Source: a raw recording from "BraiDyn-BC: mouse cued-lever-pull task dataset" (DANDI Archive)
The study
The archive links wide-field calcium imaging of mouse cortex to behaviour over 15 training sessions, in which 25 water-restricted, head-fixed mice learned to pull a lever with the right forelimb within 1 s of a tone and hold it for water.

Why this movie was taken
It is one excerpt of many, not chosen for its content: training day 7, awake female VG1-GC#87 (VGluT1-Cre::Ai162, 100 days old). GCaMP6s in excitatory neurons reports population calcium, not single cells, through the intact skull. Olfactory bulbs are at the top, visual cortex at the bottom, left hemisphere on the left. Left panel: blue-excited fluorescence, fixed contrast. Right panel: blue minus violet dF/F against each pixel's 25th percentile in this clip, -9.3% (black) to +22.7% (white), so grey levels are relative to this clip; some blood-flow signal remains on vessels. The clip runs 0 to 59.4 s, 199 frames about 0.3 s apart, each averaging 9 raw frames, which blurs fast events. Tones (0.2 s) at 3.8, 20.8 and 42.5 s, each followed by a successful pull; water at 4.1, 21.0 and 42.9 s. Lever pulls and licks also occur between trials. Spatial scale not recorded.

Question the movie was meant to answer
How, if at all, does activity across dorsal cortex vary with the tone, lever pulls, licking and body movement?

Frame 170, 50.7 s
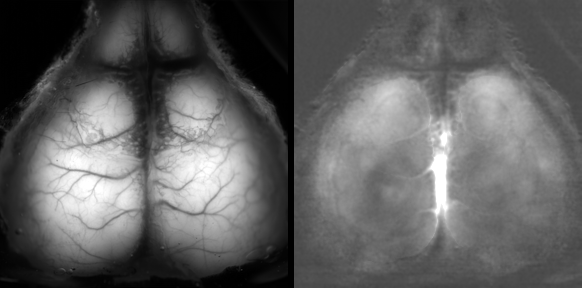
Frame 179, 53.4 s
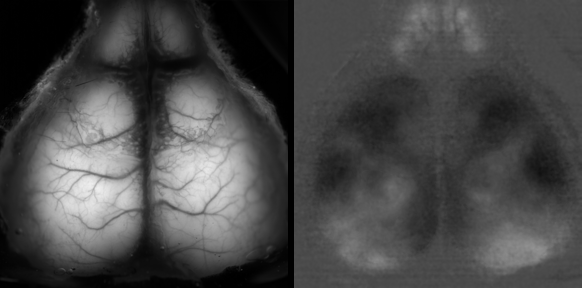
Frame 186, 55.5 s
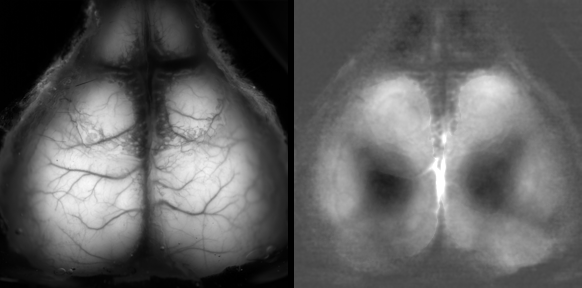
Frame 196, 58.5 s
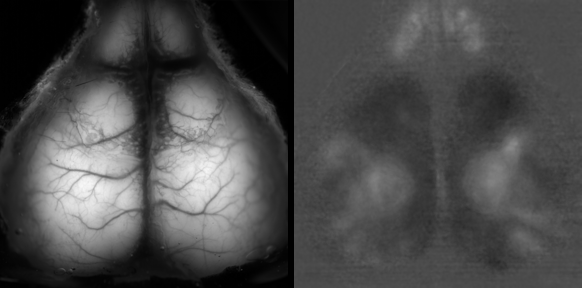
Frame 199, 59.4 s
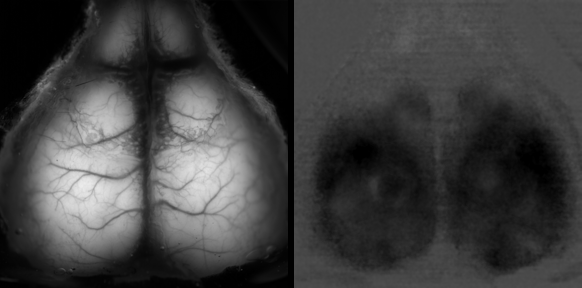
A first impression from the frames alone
Deepest trough of the clip has sharp borders and flips to strong frontal and lateral activity within about 0.3 s. At 54.3 s central and lateral cortex lie below the display floor in two smooth-edged territories, while medial frontal cortex stays near baseline and right visual cortex is spared along an oblique border. By the notes, frontal cortex and the lateral strips are strongly active one frame later. The 40.5 s trough also precedes a large frontal surge, and the 48.6 s trough precedes the 48.9 s burst. A network down state followed by synchronous rebound is one possible explanation. The trough looks deeper than simple loss of movement feedback should give, so a haemodynamic or violet-channel excursion is a serious rival. The areal borders argue against a uniform artefact only.

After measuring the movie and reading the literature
Cortex dips between movement bouts, then frontal burst
About two seconds after a mouse stopped pulling a lever, activity over much of its cortex fell to its lowest point, and within a third of a second the frontal and side regions lit up while the central body-sense area stayed low, about a second before the next pull.

Two needed tests could not be run: whether the surge precedes all movement (no video) and whether the dip is an electrical down state (no field potential). The 'rebound' test came out mostly against.

The event itself is real. After a lever bout ended at 52.4 s, fluorescence over most of dorsal cortex sank for about a second. In the next 0.3 s frame frontal cortex rose by 20 percentage points and lateral cortex by 17-21, while the central somatosensory region stayed low for about another second. It is the largest single step of the clip. The sharp edges are largely clipping: 37% of pixels are on the display floor, and unclipped blue shows gradual edges. The trough barely exceeds that at 40.8 s, and right visual cortex dipped before recovering early.

It is not mainly a violet artefact: dip and flip are in blue alone, with violet adding about 3 points to the frontal trough and lagging activity like blood volume. No shift, and no step in bulb or background. Averaging could only blur the flip. The baseline, a percentile of a busy clip, means 'below baseline' is not below true rest.

Is it a rule? Across six movies, 35 of 44 isolated bout ends are followed by bottom-quartile activity, but only 3 of 6 movies beat circular shift. Frontal rank exceeds central before 39 of 50 isolated pulls (4 of 6 movies beat shift). Of 50 fast frontal surges, 40 start with central cortex in its bottom quartile (chance about 20) and 29 have a pull within 2.1 s (chance about 14). The day-14 movie is the exception: 1 of 15. The full flip, with central cortex still low, follows 5 of 6 deepest dips here but 9 of 30 elsewhere (all). By eye the order is visible in chosen episodes of all five others.

The first reader's down state and rebound predicts that deeper dips give bigger surges. True here (rho -0.86), but in one of five other movies. The 48.9 s burst follows a shallow dip, and at 40.8 s frontal cortex already rises while central is lowest.

I therefore read it, as inference, as quiet after movement followed by frontal activation before the next action, mixed with quiet-rest fluctuation or unrecorded movement. The source paper's Fig. 7 covers pull-aligned maps, but its text does not describe this. The nearest paper, PMC10592480, already reports strong frontal fluctuations in rest that return after locomotion; PMC9671502 reports motor-cortex inhibition before self-initiated pulls. What is left is single-event timing in a lever task: a vivid case of a known kind.

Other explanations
1. Violet-channel or haemodynamic excursion as main cause: about 7%. Trough and flip are in blue alone. Inferred violet at frame 182 is -0.9 in central cortex (a lower bound, because of the floor) and +3.1 in frontal cortex, so correction deepens the frontal trough from about -3 to -6. Violet anticorrelates with blue at about 0.9 s lag (r -0.83 central, -0.65 frontal). No calcium-insensitive control mouse was available.
2. Down state with rebound set by depth: about 10%. For: rho -0.86 over 18 dips here, stronger than all shifts. Against: other movies +0.23, -0.17, -0.17, -0.62, -0.16; only #52 beats shift at the main setting and results vary with window. The 48.9 s burst, with a similar step map (r 0.80), follows a shallow dip (global -1.8), and at 40.8 s frontal cortex is already rising while central is at minimum.
3. Unrecorded whisker, paw or face movement driving the surge: about 30% as a contributor, overlapping the main explanation; not separable here.
4. Quiet-rest frontal fluctuation unrelated to pulls: likely contributor, dominant in the day-14 movie.
5. Splice, illumination step or motion: under 3%.
6. Averaging, baseline or excerpting: nine-frame averaging can only blur, so it cannot create the flip but limits its timing to 0.3 s. The 25th-percentile baseline of a busy clip makes rest look negative, so 'below baseline' is not below true rest. Plain subtraction differs from the authors' regression and adds about 3 points to the frontal trough. Clips are one-minute excerpts, so rates do not describe sessions.

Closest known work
Nearest, PMC10592480 (opened, passages; Cell Rep): wide-field imaging in spontaneously behaving mice. Same: strong bilateral anterior-lateral frontal fluctuations in quiet rest, frontal desynchronised from posterior cortex, variance returning after locomotion offset, not explained by overt movement. Differs: locomotion, no lever task, no single-dip timing or depth test. Left as new: the dip, flip and pull timing on single events in a lever task, a small addition.
PMC9671502 (opened, passages): Mitelut et al., self-initiated lever pulls. Same: motor cortex inhibited from about 5 s before pulls, less body movement beforehand. Differs: averages, slower, isolated from earlier pulls.
PMC10120783 (opened, passages): activation falls below rest during motorised stopping; anterior M2 stays up after spontaneous offset. Differs: treadmill, averaged.
PMC8285666 (opened, passages): frontal excitation coinciding with orofacial sensorimotor deactivation. Differs: whisker-cued delay task.
PMC12871110 (opened, passages): motifs about 0.3-1 s before spontaneous forepaw movement. Differs: no deactivation in the passages read.
PMC7332290 (opened, passages): frontal rise before early licks; weaker match.

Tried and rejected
A check used a right-panel start of 291 instead of 294 px; values quoted from it carry that 3 px offset. Corrected depth below -9.3% cannot be recovered. Depth-to-surge test over three prominences and three horizons: robust only here, partly in #52, and in #53 only at the longest window (rho -0.7 to -0.8). Rise size against depth rejected: a deeper start gives a larger rise by construction. Post-pull dip tested twice: raw values marginal (output truncated after the third movie); ranks, stricter isolation and some merged bouts gave 3 of 6 movies below 0.05, so it depends on the choice made. Fixed-rule repeat test: 0 of 6 dips in #53, 1 of 6 in the day-10 movie. Central rank before pulls is low by shift test in only 3 of 6 movies, and frontal-minus-central fails in the day-10 and day-14 movies (p 0.125, 0.142). Chance counts were summed by hand from a check. No correction for multiple tests. Regions placed by hand, not by atlas. Episodes in a check were chosen.

